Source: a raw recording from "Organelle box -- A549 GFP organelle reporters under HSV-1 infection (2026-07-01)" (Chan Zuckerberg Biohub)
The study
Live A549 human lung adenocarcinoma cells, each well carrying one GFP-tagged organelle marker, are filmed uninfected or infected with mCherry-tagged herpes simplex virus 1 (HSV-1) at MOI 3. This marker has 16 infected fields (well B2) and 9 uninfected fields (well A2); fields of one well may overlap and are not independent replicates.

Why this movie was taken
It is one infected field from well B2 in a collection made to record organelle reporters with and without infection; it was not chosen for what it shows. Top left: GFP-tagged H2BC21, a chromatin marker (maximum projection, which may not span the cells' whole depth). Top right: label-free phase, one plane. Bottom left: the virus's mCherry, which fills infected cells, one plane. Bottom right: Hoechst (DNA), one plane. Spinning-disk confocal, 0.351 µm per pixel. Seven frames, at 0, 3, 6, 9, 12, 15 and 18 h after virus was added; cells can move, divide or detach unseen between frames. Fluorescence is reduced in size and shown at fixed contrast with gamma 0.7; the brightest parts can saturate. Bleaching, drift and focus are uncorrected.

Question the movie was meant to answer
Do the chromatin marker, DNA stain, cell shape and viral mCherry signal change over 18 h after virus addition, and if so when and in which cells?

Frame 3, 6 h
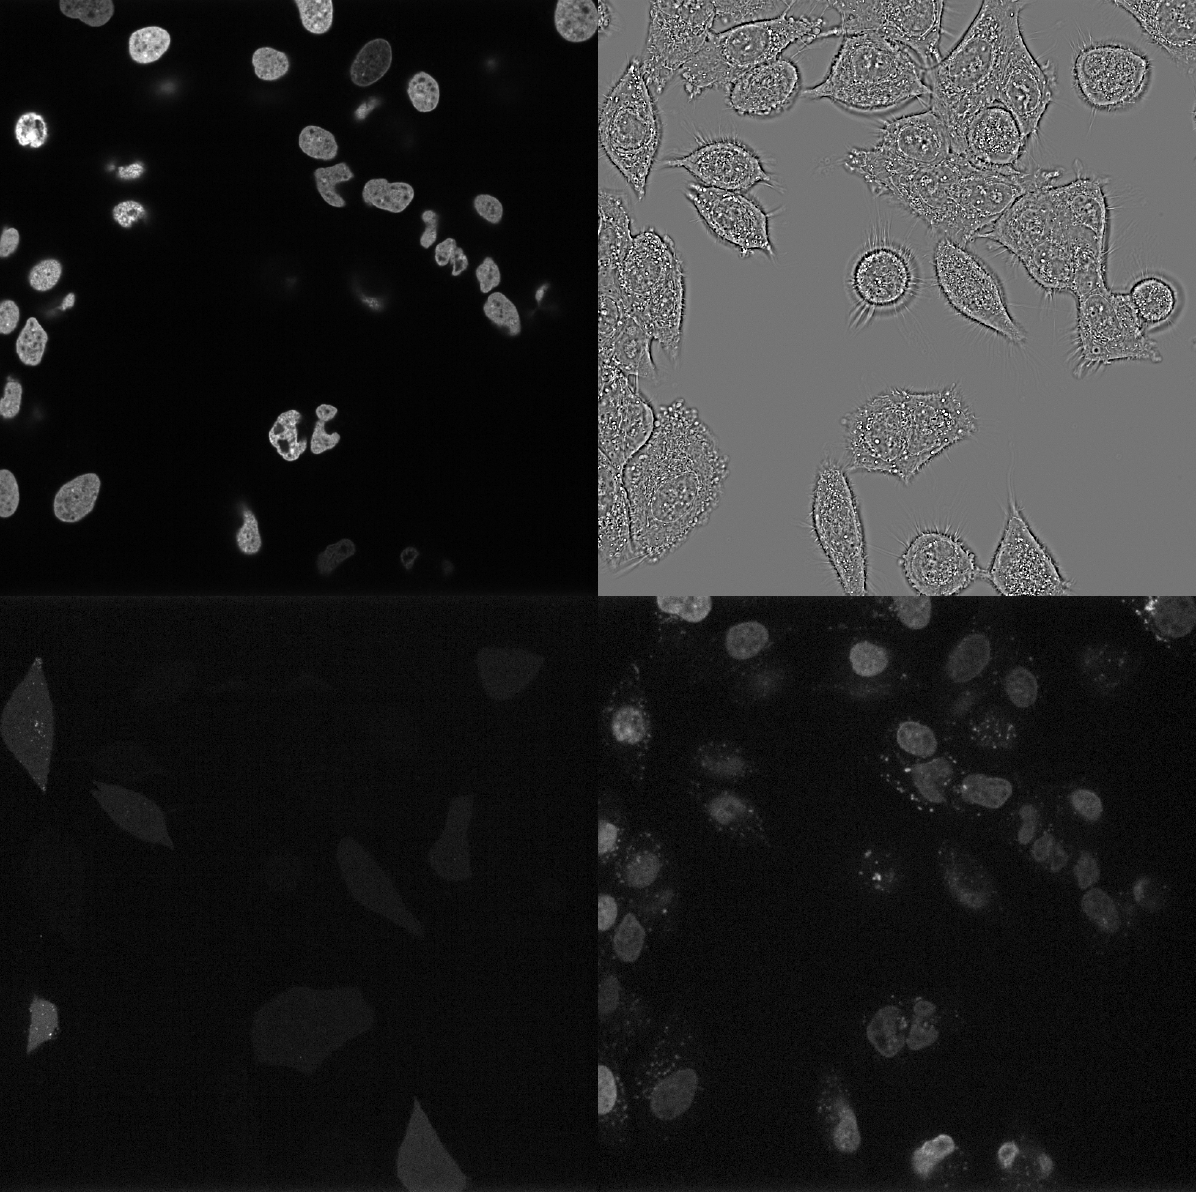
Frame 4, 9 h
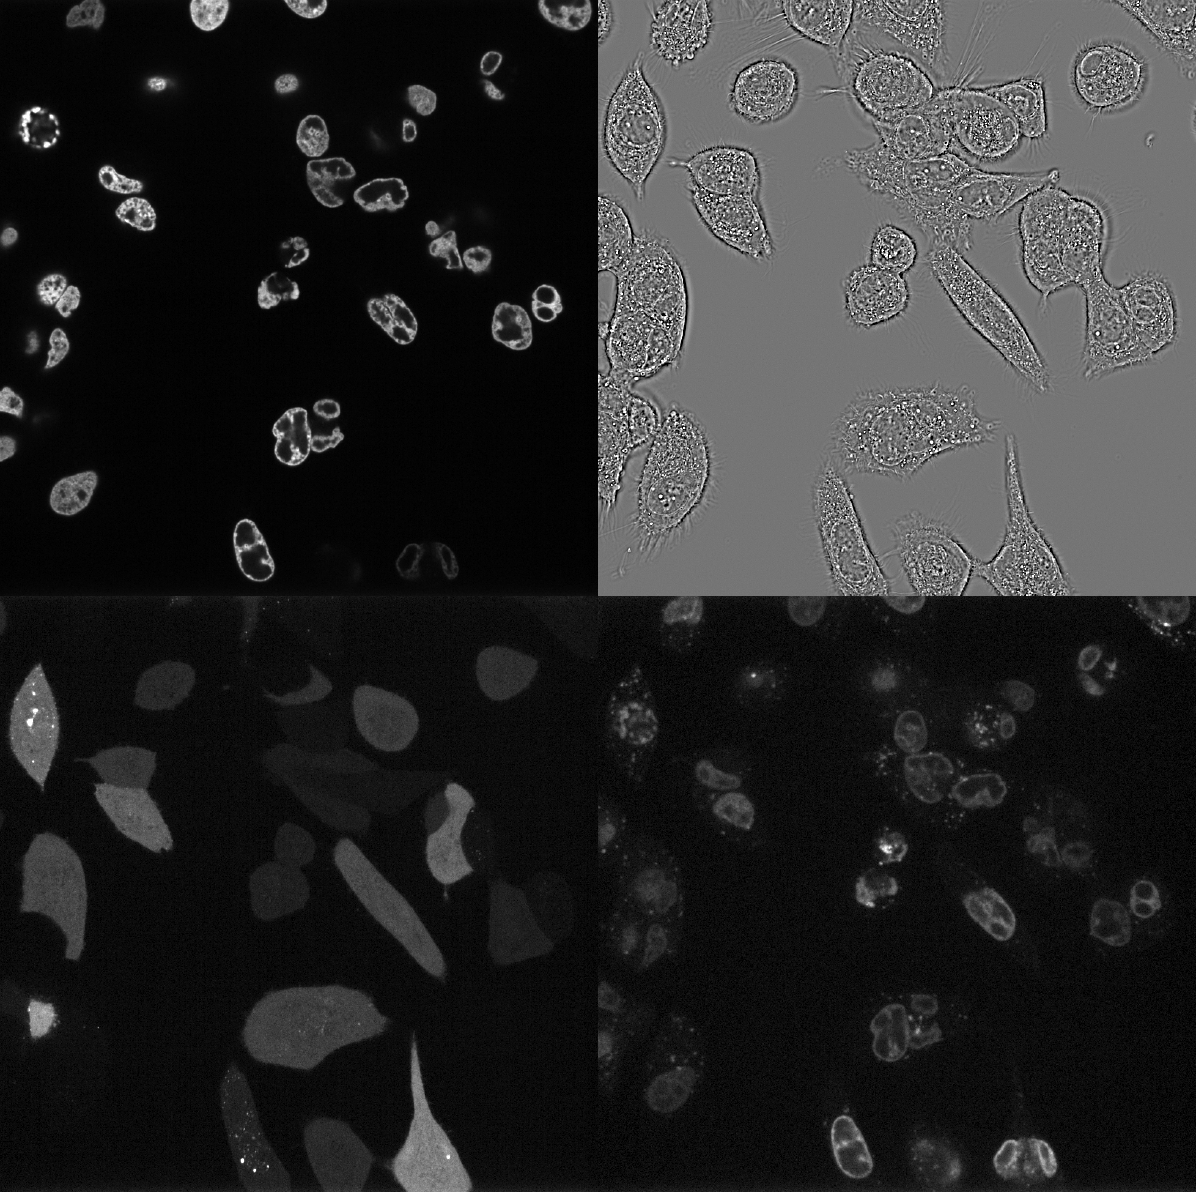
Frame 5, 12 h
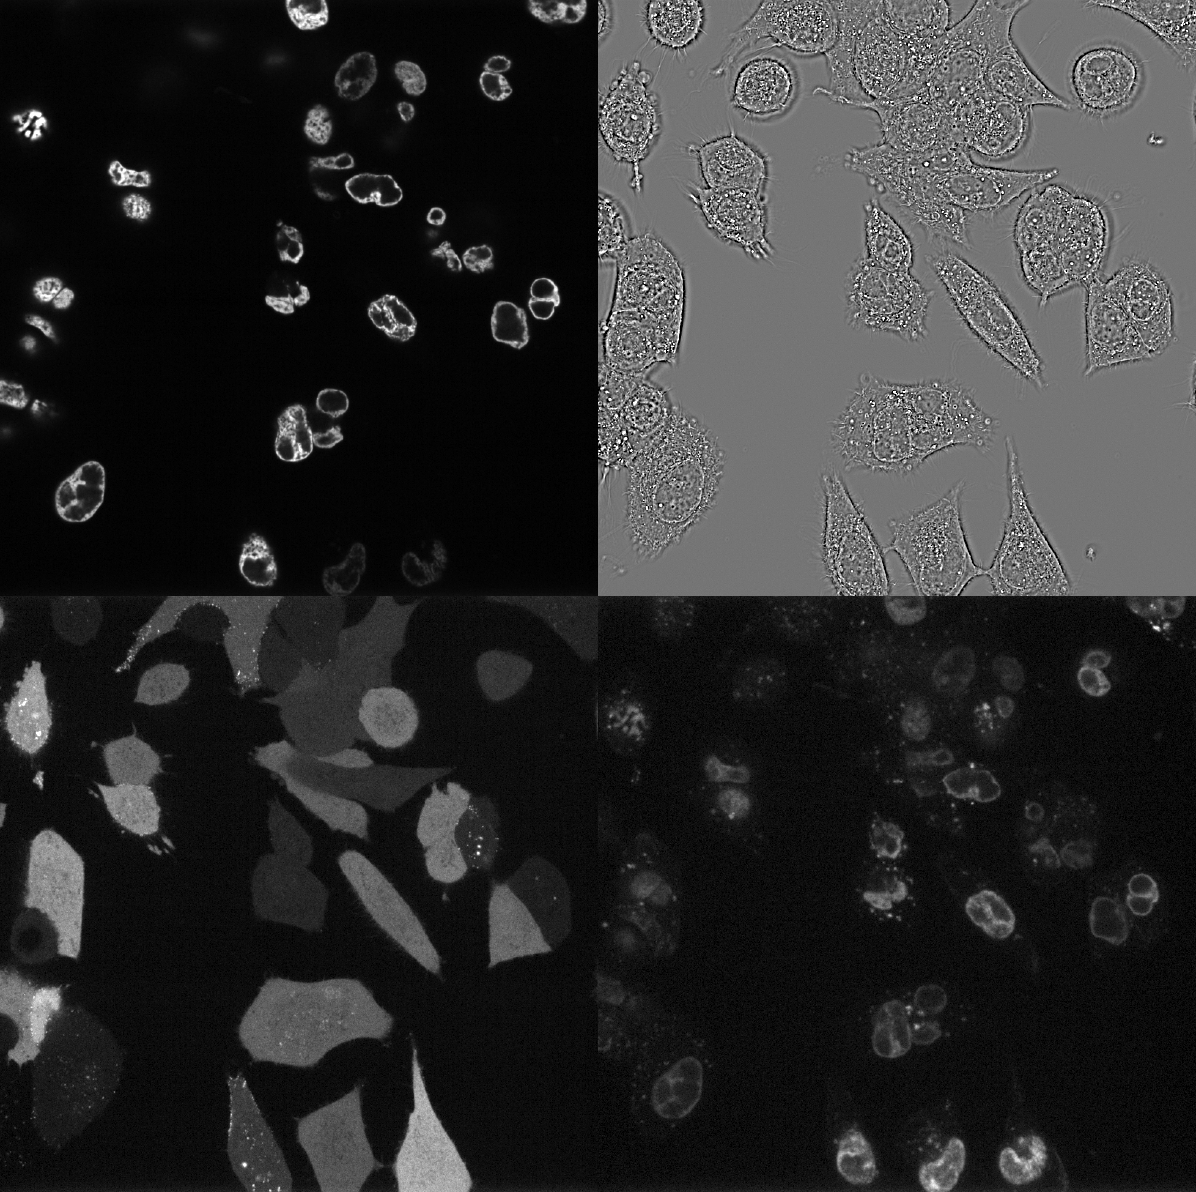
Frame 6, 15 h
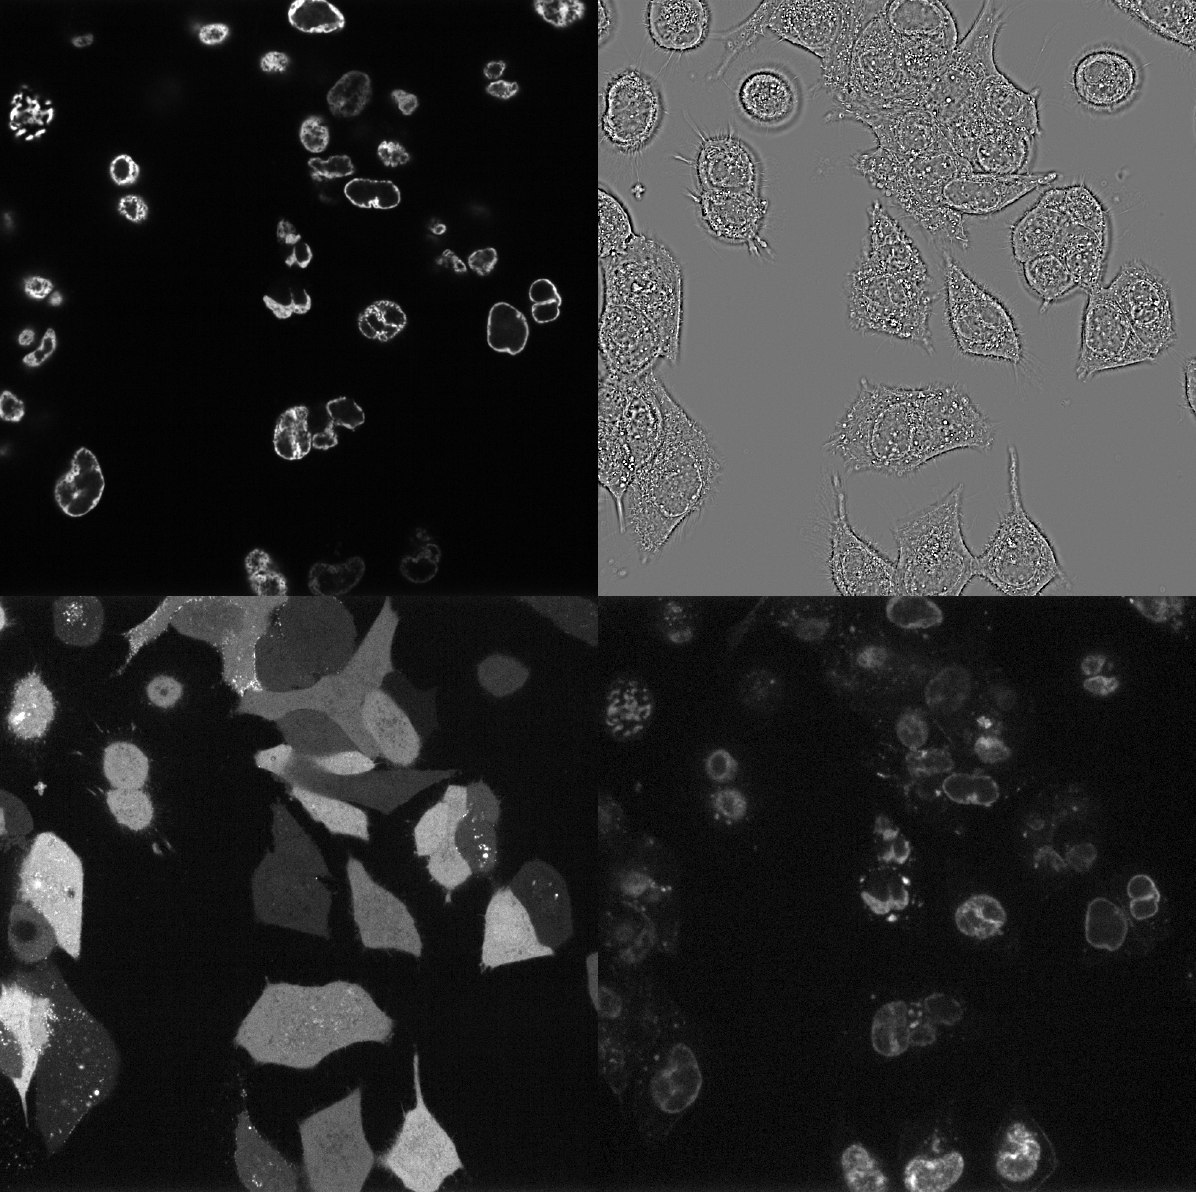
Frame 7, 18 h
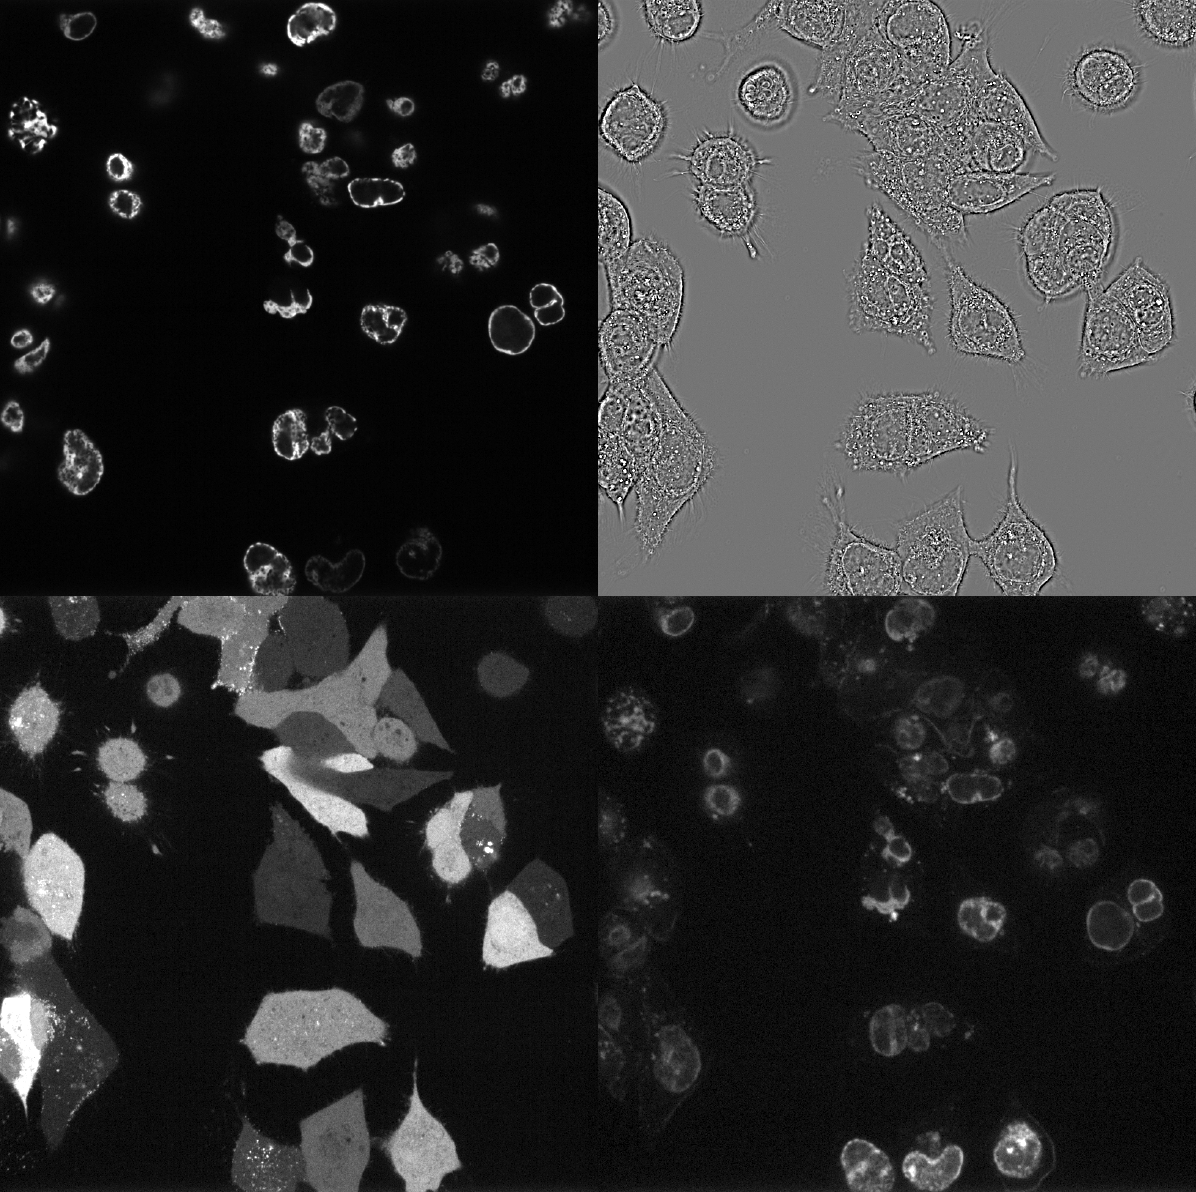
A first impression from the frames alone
Bright mCherry spots appear in dim cells that touch very bright neighbours. Seen: both cells have low diffuse mCherry but carry bright spots, and each touches a much brighter cell. Spots in the lower-left cell increase from 12 to 18 h and look densest toward its bright neighbour. Inference: the dim cells may take up mCherry-containing vesicles or fragments from their neighbours, which would make the spots a sign of transfer rather than of the cell's own viral stage. This could explain why spots do not track stage. Own aggregates, lysosomes, or bright-cell processes lying over the dim cell are alternatives, and other spotted cells do not clearly fit.

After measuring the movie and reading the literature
Red spots also in a cell touching nobody
Two faintly red herpes-infected cells that touch brighter cells do carry red spots, but at least one isolated faint cell forms similar spots, and in the one cell where it was measured the spots do not crowd toward the bright neighbour, so these films give no good evidence that the spots were passed between cells.

Whether contact with a bright neighbour makes spots more likely could not be settled here, and the origin of the spots cannot be tested with one colour. What can be said is narrower.

The reader saw two weakly red infected cells, each touching a brighter one, with bright mCherry spots. Both are real and begin faintly by 9 h. In the lower-left cell, interior spot number does not rise after 12 h (74, 67, 49), though the spots brighten from 12 to 15 h, and distances from the bright cell match random placement in all three frames. The crowding seen by the reader is a granular fringe at the contact, outside that test and perhaps lobes of the bright cell above it (inference).

If contact were required, isolated cells should lack spots. One cell in field B_2_4 contradicts this: phase shows it separate from neighbours in plane from 6 to 15 h, and its puncta rise from 2 at 9 h to 28 at 12 h, then form large blobs. It is one cell, it touched neighbours at 0-3 h, and material carried through the medium is not excluded.

Pooled over four infected fields of one well, dim cells with a brighter contact were spotted in 11/14, 19/32, 26/43 and 20/35 cases at 9, 12, 15 and 18 h; those without in 13/25, 10/23, 7/16 and 12/22. The direction favours contact each time, without significance (p 0.16 to 1.00), and it reverses at 18 h when edge cells are left out. Contact cells are dimmer, which favours detection; an absolute threshold points the other way at 15-18 h. Segmentation is imperfect. A moderate link remains possible.

Both named cells are themselves infected, with diffuse reporter and rearranged chromatin. The simplest reading, at about 70%, is that most spots are the cell's own: mCherry persisting in lysosome-like vesicles, a known property, or its own particles at edges and junctions, as published for HSV-1. Neither compartment is shown. Receipt of vesicles or of particles from neighbours each gets about 12%; both kinds of transfer are known in other settings.

The mCherry panel is a single plane, so projection did not make the spots, but overlap outside that plane and contacts between 3-hour frames are invisible. The one uninfected field opened is nearly blank. No paper accompanies the record. Differently coloured viruses in co-culture, with a lysosome label and z stacks, would decide it.

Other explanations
(a) Neighbour-derived mCherry vesicles or fragments as the main source: about 12%. For: both named cells touch bright cells; contact cells are more often spotted at 9, 12, 15 h, not significantly; puncta appear while diffuse signal is low. Against: the isolated round cell, no gradient. Needed test, not possible here: two colours plus an endosome or lysosome label. Vesicles carried through the medium would not need contact and are not excluded by an isolated cell.
(b) Virus particles received from a neighbour as the main source: about 12%. For: bright lines along borders and a newly abutting spotted cell in field B_2_0 (folder other4), a single case that fits own particles equally well.
(c) Lobes of the bright cell lying over the dim one: likely for the granular contact fringe of the lower-left cell, under 5% for interior puncta; z stacks would be needed.
(d) Noise, autofluorescence or dye bleed-through: under 5% for the named cells. Against this dismissal: in the isolated round cell at 15 h, Hoechst and GFP at puncta exceed the shifted control (20.4 vs 10.9±4.8; 75 vs 50±19), about 2 and 1.3 SD; also mildly in GFP at 12 h (3.3 vs 2.3±0.7). Probably position over the chromatin rim, not tested.

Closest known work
PMC10883806 (opened, passages), nearest: live HSV-1 imaging with gM-pHluorin and mRFP-VP26. Same: puncta gather at cell periphery, protrusions and cell-cell contacts, and clusters occasionally pass to a neighbour. Differs: structural tags identify particles, fast imaging, not A549 in the parts read; here the reporter fills the cell and particles are not identified.
PMC3931630 (opened, passages): mCherry keeps fluorescing in lysosomes. Offers a cell-own origin; no virus.
PMC5923088 (opened, passages): microvesicles from HSV-1-infected cells are taken up by and infect other cells. Isolated vesicles, not contact in situ.
PMC5142513 (not opened, abstract): HSV-encoded eGFP and tunnelling nanotubes; a lead.
PMC6570482 (not opened, abstract): HSV-1 infection varies between cells; a lead for dim beside bright cells.
Left as new: nothing established beyond mCherry puncta in dim A549 cells of this unnamed reporter virus.

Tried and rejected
Automatic mask of the lower-left cell took in background at 9 and 18 h; its values were dropped and a hand-drawn mask used. The first pooled comparison crashed and was rerun. The gap script in a check picked the wrong or a merged component for the round cell at 15-18 h and for the bottom main-field cell, so those gaps are not used; phase was checked instead for the round cell. The bottom main-field cell (about 50 puncta at 9 h) is no longer counted as isolated: it is cut by the frame edge and has close neighbours. Counts for the right cell at 15-18 h in a check are unreliable because background passed the analysis limit. Pooled cells include segmentation merges and slivers, repeat across times and come from one well. 'No brighter contact' also includes cells touching equally bright or slightly brighter cells (overlay), so it is not an isolated group.
RAW DATA LIMITS: mCherry is a single plane, so no projection or averaging creates its spots, but contacts or overlap outside the plane are invisible; the GFP panel is a maximum projection. Resizing, gamma and fixed contrast change apparent brightness; values were linearised by inverting gamma. Three-hour gaps hide brief contacts.

